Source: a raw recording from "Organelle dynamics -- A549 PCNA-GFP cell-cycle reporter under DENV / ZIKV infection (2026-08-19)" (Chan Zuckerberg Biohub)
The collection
Live A549 human lung adenocarcinoma cells, endogenously tagged with PCNA-GFP, were filmed as uninfected control (well B2), with Dengue virus (B3) or with Zika virus (B4), 25 fields each, to follow a cell-cycle reporter and label-free cell appearance during infection. 70,000 cells were seeded per well.

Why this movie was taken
It is one field of the Zika well (B4, MOI 5), not chosen for what it shows, and may be uneventful. Left: PCNA-GFP fluorescence (white), a reporter of S-phase DNA replication foci. Right: label-free phase of the same field, one plane. There are 67 frames, 30 min apart, from 5 h to 38 h after infection; virus was added before filming began. Scale 0.227 µm per pixel (original file). Limits: no channel shows which cells are infected. Fluorescence is a projection that may not span the full cell depth, reduced in size, with gamma 0.55 and fixed contrast; the brightest parts can saturate. Bleaching, drift and focus are uncorrected. Fields of one well can overlap, so they are not independent replicates.

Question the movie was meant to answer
How, if at all, do the PCNA-GFP signal (level, pattern and location), cell-cycle behaviour, and cell shape and number change over this period in a Zika-exposed well, and does this differ from the uninfected and Dengue wells?

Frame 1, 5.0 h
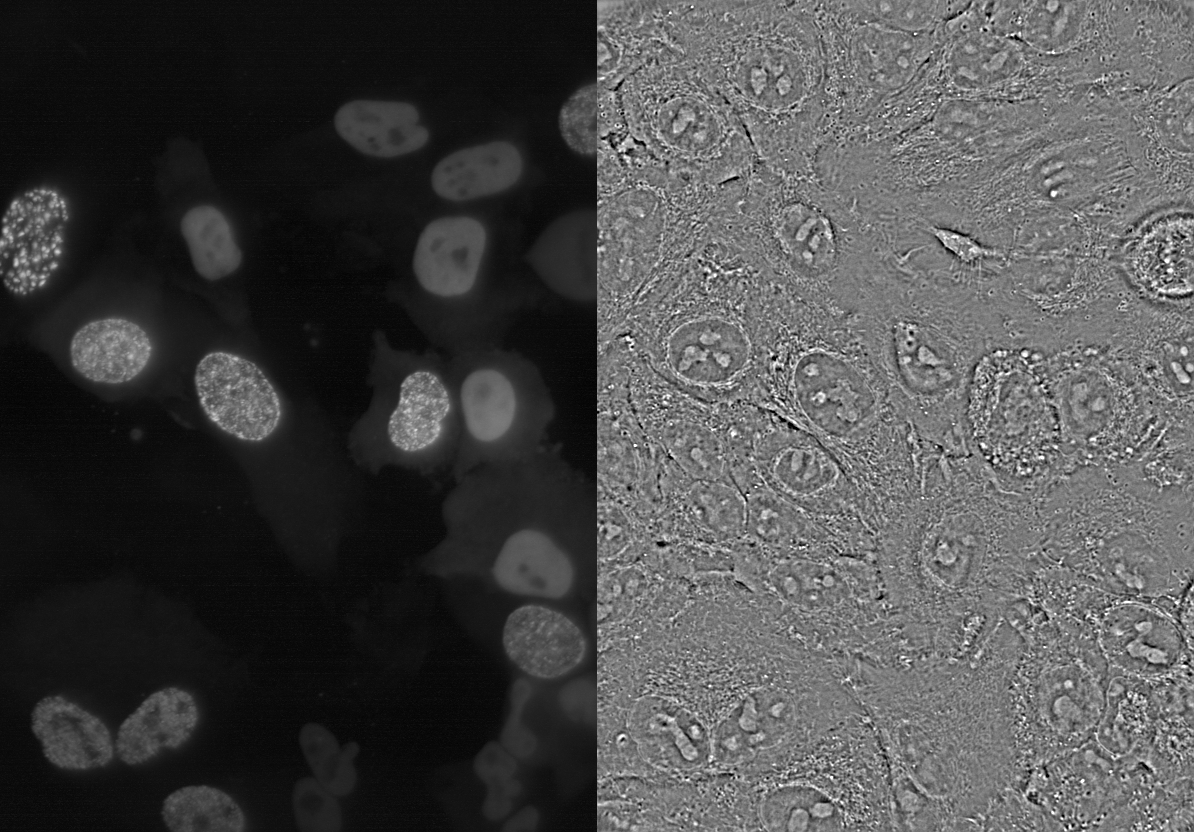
These A549 lung carcinoma cells carry GFP on PCNA, the ring-shaped clamp that holds DNA polymerases on the template. In S phase PCNA gathers at replication sites, while in G1 and G2 it is spread through the nucleoplasm, so its pattern reports replication in each living cell. Zika virus copies its RNA on ER membranes in the cytoplasm, and the experiment asks whether infection disturbs the host cycle or survival.

At 5 h the culture is still cycling and unsynchronised. Several nuclei are filled with fine PCNA foci, consistent with early to mid S phase, while one at the edge of the field has fewer, coarser foci, probably late-replicating heterochromatin. Others hold smooth PCNA that leaves nucleoli dark, so they are in G1 or G2, which one frame cannot separate. A rounded cell with dim, diffuse PCNA is probably in mitosis. Two adjoining nuclei share a similar S-phase pattern, suggesting a binucleate cell or sister cells in step.

Many flat cells visible in phase have little or no PCNA-GFP, perhaps because they are untagged or express little. Most cells are spread and attached; one replicating cell is strikingly granular, but that alone does not identify infection.

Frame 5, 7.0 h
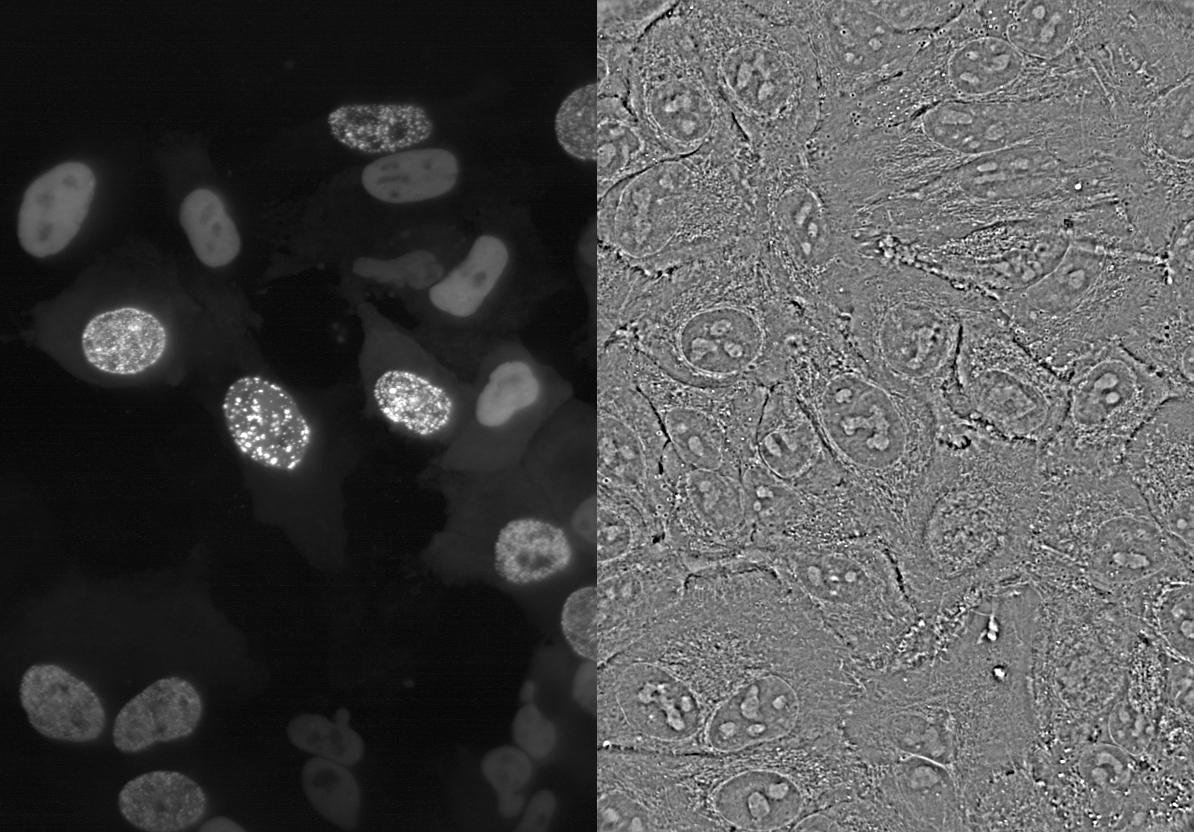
The cell cycle is still running through this stretch, with cells both entering and leaving S phase. The edge nucleus with coarse foci loses them by 6.0 h and turns smooth, so it was finishing late S and is now probably in G2. The central nucleus goes from fine foci to a few large clumps in two hours, as PCNA shifts from early and mid-replicating DNA to late domains, probably heterochromatin. Two smooth nuclei gain foci, one from 6.0 h and one only at 7.0 h, which places them in G1 before. The adjoining pair keeps matching fine foci.

The rounded cell was in mitosis and now leaves it. At 5.5 h it is a stretched, granular body with diffuse PCNA, pinched in the middle, and a thin bridge then links the part that stays to a body at the field edge, as expected of two daughters still joined by a midbody. From 6.0 h the visible daughter has a dim, misshapen nucleus, low in PCNA as a new G1 nucleus should be. The granular replicating cell also flattens and loses its granular look while still in S phase, which argues against dying. Nothing here shows a viral block to replication.

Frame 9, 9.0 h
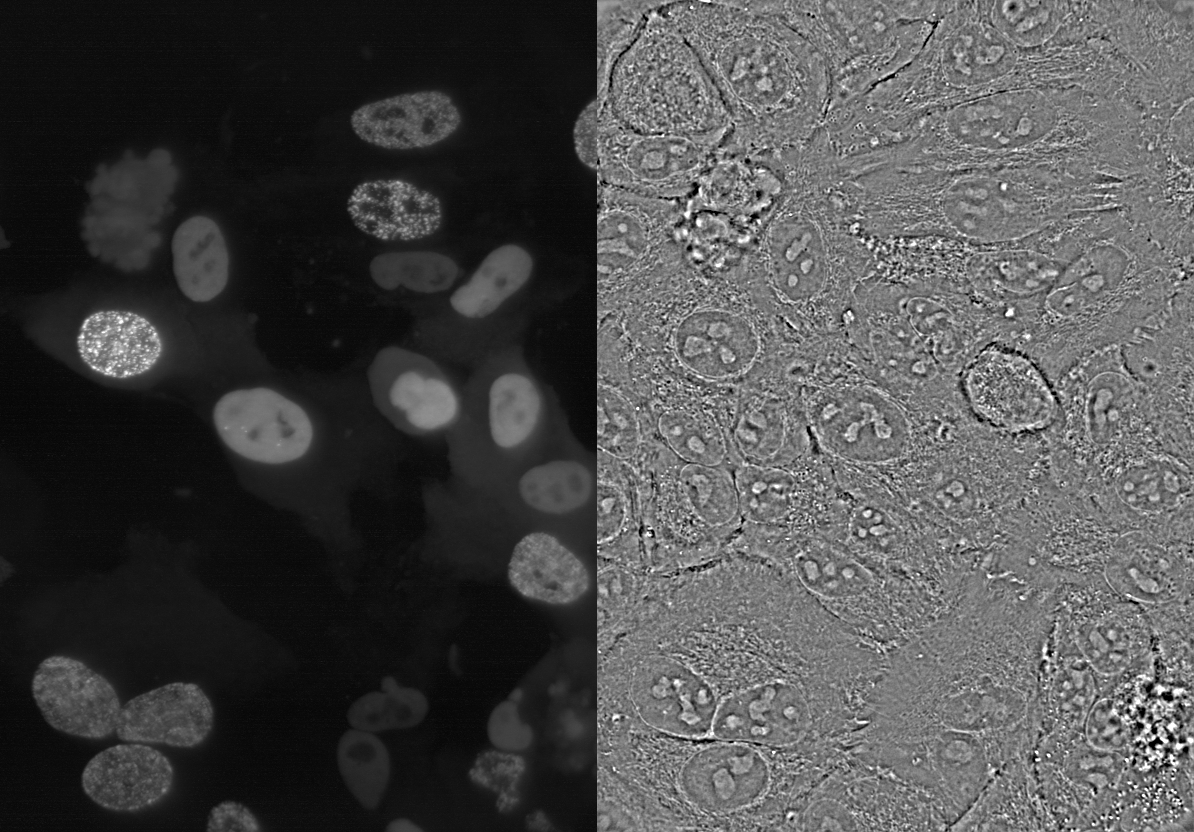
The cycle continues to mitosis in this Zika-exposed field. The smooth upper-left nucleus was in G2: it indents by 8.0 h as its cell rounds, and by 8.5 h PCNA is dim and diffuse in two rounded bodies, as expected after nuclear envelope breakdown and division. At 9.0 h both bodies bleb strongly and PCNA is not yet visibly back in nuclei. Blebbing is common as daughters separate, but a failing division is possible. Two untagged cells are also in mitosis at 7.5 h: one shows paired bars, probably separating chromosomes, and its rounded neighbour has a single plate.

The central nucleus loses most late foci within 30 minutes and is essentially in G2, supporting the earlier late-S reading. Its right-hand neighbour finishes S by 8.5 h, and its cell is already rounded with PCNA in a deformed nucleus. That is an unusually quick move towards mitosis, though stress rounding cannot yet be excluded. A smooth upper nucleus gains foci between 8.5 and 9.0 h, entering S, and a lobed nucleus at the lower right does the same by 8.5 h. A granular, blebbing cell nearby may be dividing or dying.

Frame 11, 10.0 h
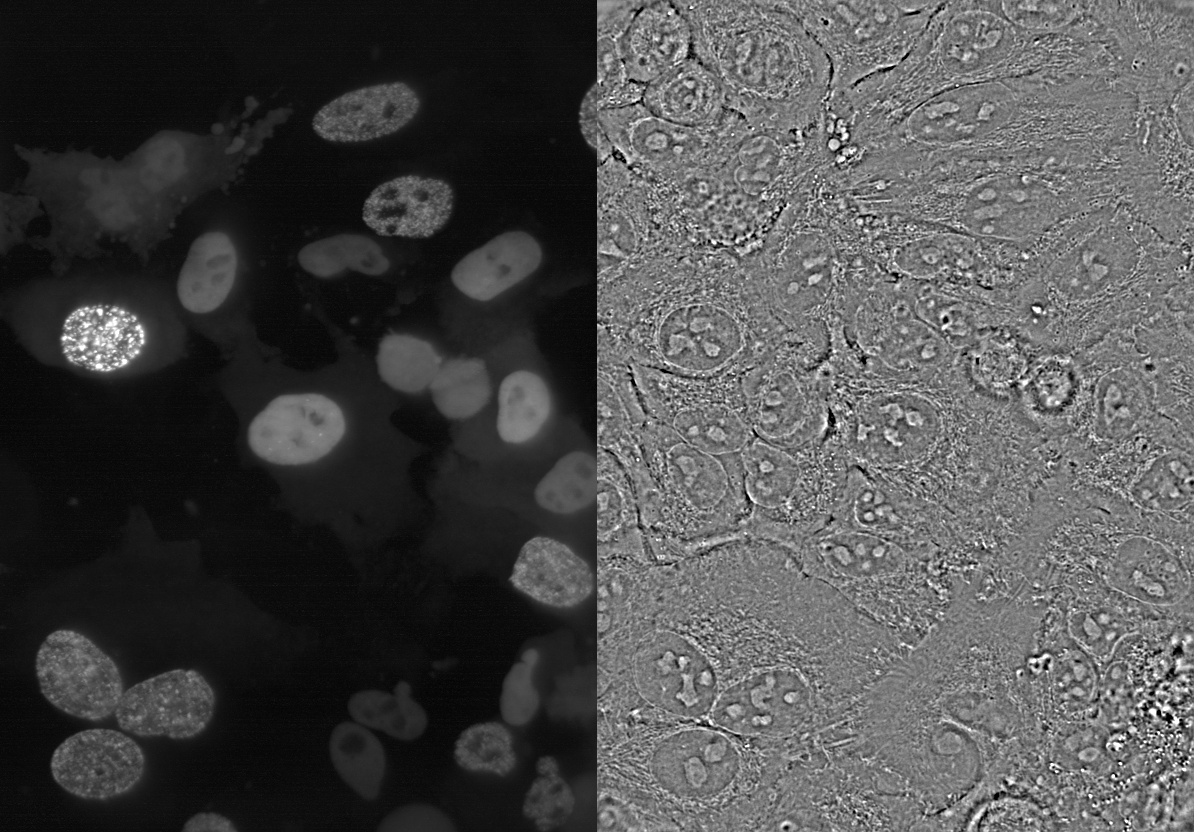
Mitosis is completing in this Zika-exposed field. The rounded cell right of centre was in late G2 or prophase at 9.0 h: by 9.5 h PCNA fills the whole sphere, as expected after nuclear envelope breakdown, and by 10.0 h two daughters lie side by side with PCNA still diffuse. Its last foci were gone by 8.5 h, so its G2 lasted only about an hour. An untagged cell at the upper left also splits into two daughters by 9.5 h, and they are already flattening.

The blebbing upper-left cell survives, stops blebbing and spreads within an hour, leaving a ragged trailing edge. PCNA is faintly concentrated in one nucleus and perhaps a second, but no clear boundary separates them, so overlapping daughters or a binucleate cell both remain possible.

The left nucleus gains brighter, coarser PCNA foci, moving from mid towards late S phase. The lower-right granular cell is still unresolved.

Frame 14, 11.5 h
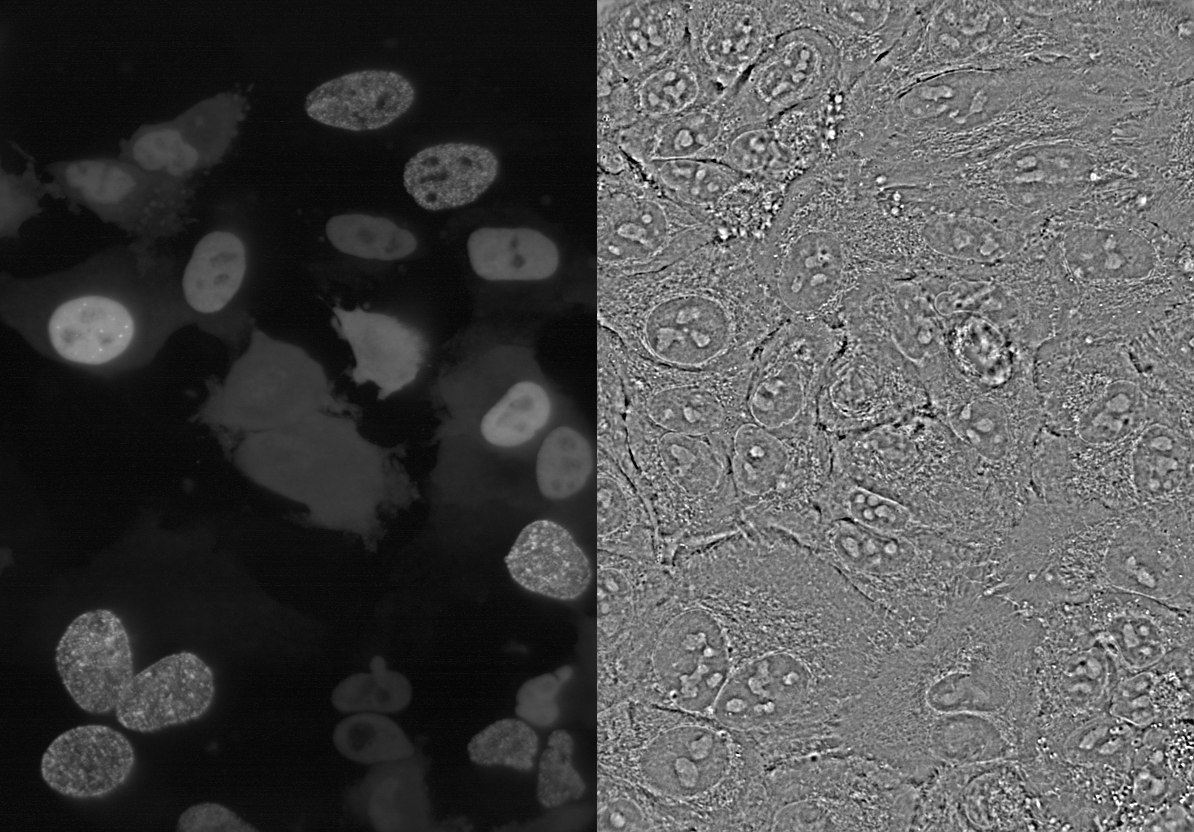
The central cell now goes from G2 through division. Its nuclear PCNA spreads throughout a rounded cell by 10.5 h, where a faint band that PCNA avoids is probably the metaphase plate. Two daughters are apparent at 11.0 h and already flat at 11.5 h, though PCNA has not clearly returned to nuclei. Its G2 therefore lasted about three hours. The left nucleus keeps bright, coarse foci until 11.0 h and loses them by 11.5 h, leaving only specks, so it has essentially finished S phase.

The upper-left division succeeded: by 11.0 h two separate cells each have a PCNA-containing nucleus. The pair right of centre is now less certain, because from 10.5 h one bright, blebbing, then spiky body dominates, with at most a dimmer lobe behind it. Cytokinesis may have regressed, or the daughters may overlap.

The three lower-left nuclei stay in S phase. The lower-right cells become less granular, and their lobed nuclei keep PCNA foci, which argues against widespread death there.

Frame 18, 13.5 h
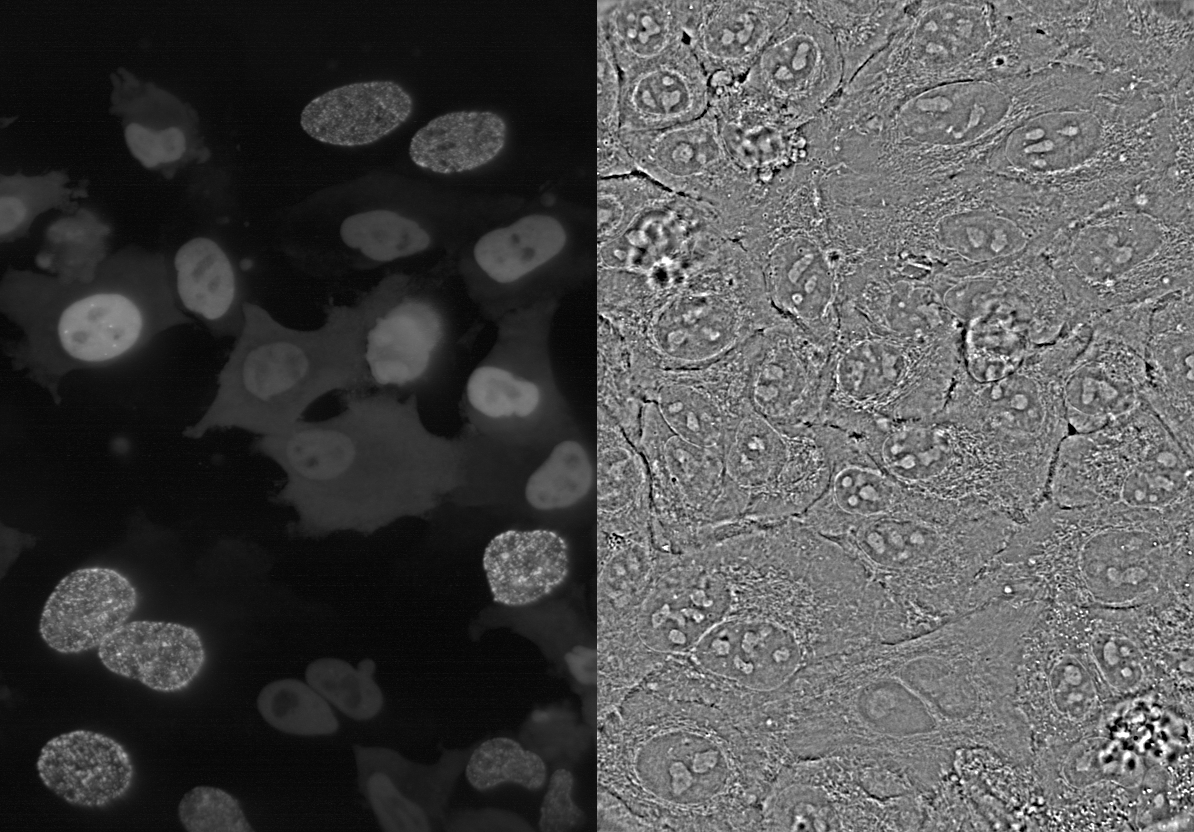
The central cell's two daughters are rebuilding nuclei and entering G1. Faint PCNA-containing nuclei appear by 12.0 h and sharpen until 13.5 h, with dark nucleoli returning, but much PCNA is still cytoplasmic, so nuclear import continues for hours after division. Neither nucleus shows foci, so replication has not restarted.

The upper-left division did produce two cells, but its success is now less certain: one daughter turns coarsely granular by 12.0 h, loses a clear PCNA nucleus and rounds up, probably dying. Its sister keeps a nucleus, though its cell is also becoming granular. Another blebbing cell appears at the lower right by 13.0 h. Death or contraction is possible, and viral damage cannot be separated from other stress.

The mitotic body right of centre still shows no resolved second daughter; PCNA is gathering into a lobed mass at 13.5 h, which favours failed cytokinesis without proving it.

The lower-left nuclei and one at the right develop coarser, brighter foci, advancing through S phase. The adjoining pair stays in step.

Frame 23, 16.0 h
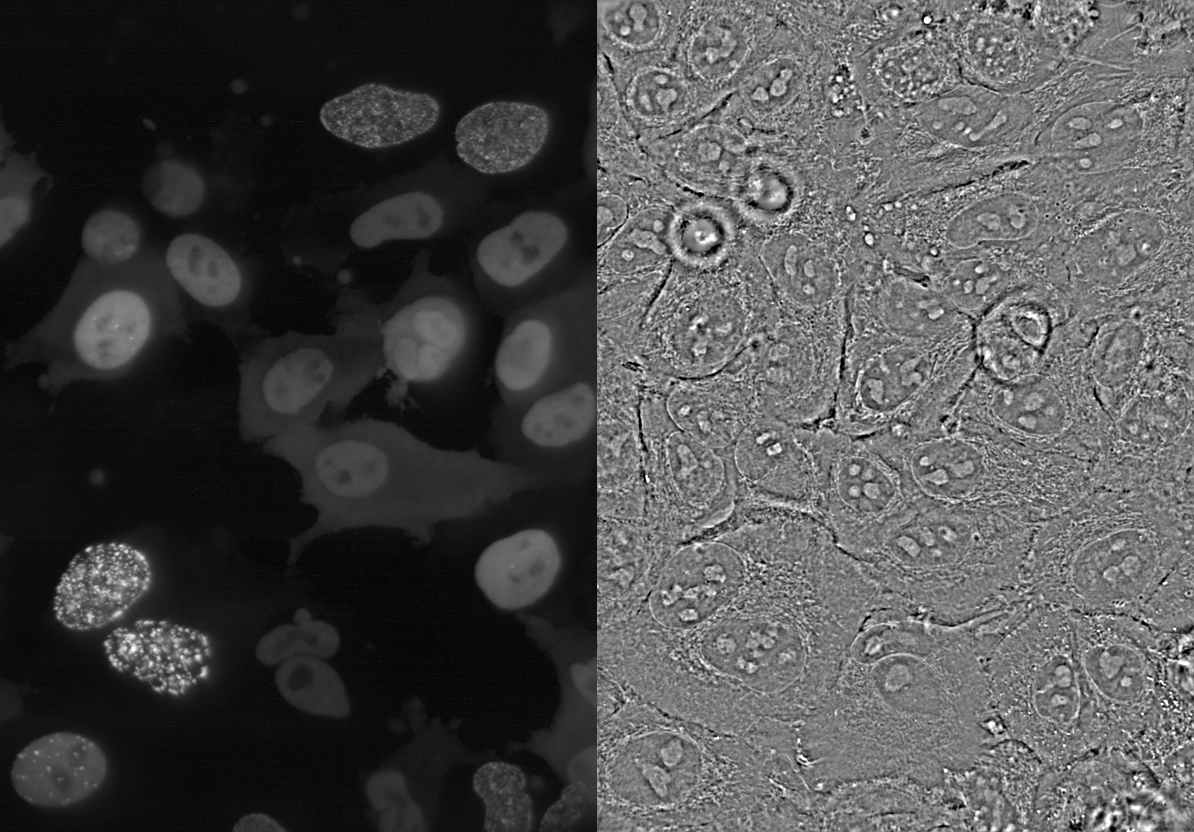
Both daughters of the upper-left division now appear to be dying, so that division did not yield lasting cells. The granular daughter, in trouble about 3.5 hours after separation, becomes a small, smooth sphere by 14.5 h. Its sister loses its PCNA nucleus in violent blebbing from 14.0 h, about 5.5 hours after separation, and ends the same way by 15.5 h. Blebbing then smooth rounding suggests apoptosis followed by membrane failure, but without a death marker or infection label neither the mechanism nor a viral cause is established.

Elsewhere replication runs to completion. The right-hand nucleus, in S phase since 6.0 h, gathers PCNA into large late-S foci by 15.0 h and is nearly smooth at 15.5 h, an S phase of about 9.5 hours; the lower-left nucleus follows 30 minutes later. Both have essentially reached G2. The adjoining pair enters late S in step, while the two upper nuclei keep fine foci.

The mitotic body right of centre now shows at least two nuclear lobes within one rounded outline. Failed cytokinesis and daughters stacked on each other both fit. The central daughters' nuclei stand out more from cytoplasm but lack foci, consistent with G1.

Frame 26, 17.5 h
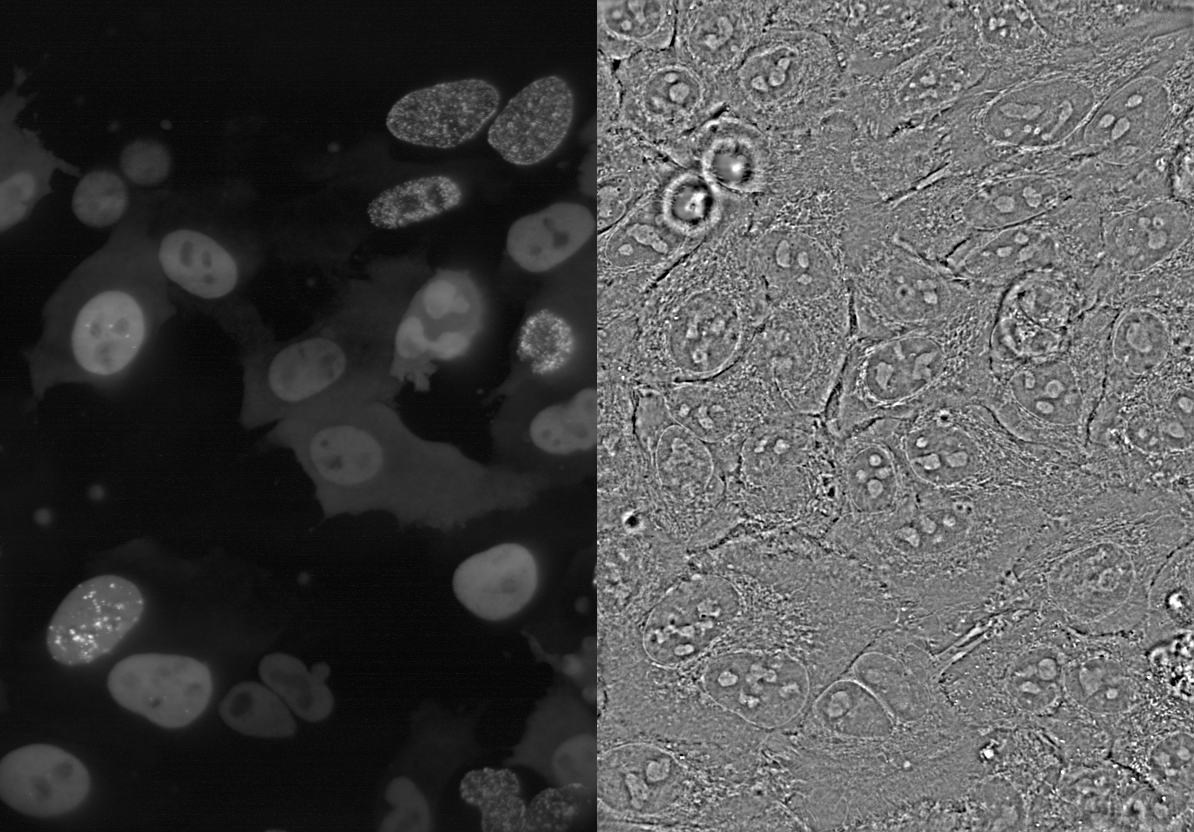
Replication ends in one pair of nuclei and starts in others. The lower nucleus of the adjoining pair loses most of its coarse late-S foci by 16.5 h and is nearly smooth, so essentially in G2, at 17.0 h. Its partner keeps dense foci until 17.0 h and drops to scattered clumps at 17.5 h. The lag of about an hour is modest, and no cell border is visible between the two nuclei, so one binucleate cell remains as likely as two sisters.

Two cells enter S phase. The nucleus below the upper two has foci by 17.0 h; it belongs to the cell that left mitosis near 5.5 h, giving it a G1 of about 11 hours. A right-hand nucleus follows by 17.5 h after staying smooth since filming began, so its G1 lasted at least 12 hours.

The mitotic body right of centre now holds about three PCNA-rich lobes in dimmer cytoplasm: either a failed division with a multilobed nucleus, or overlapping daughters.

The left nucleus still has a few PCNA specks about six hours after its main foci vanished, a longer apparent G2 than its neighbours had; lingering replication or repair is possible. The central daughters remain without foci, consistent with G1.

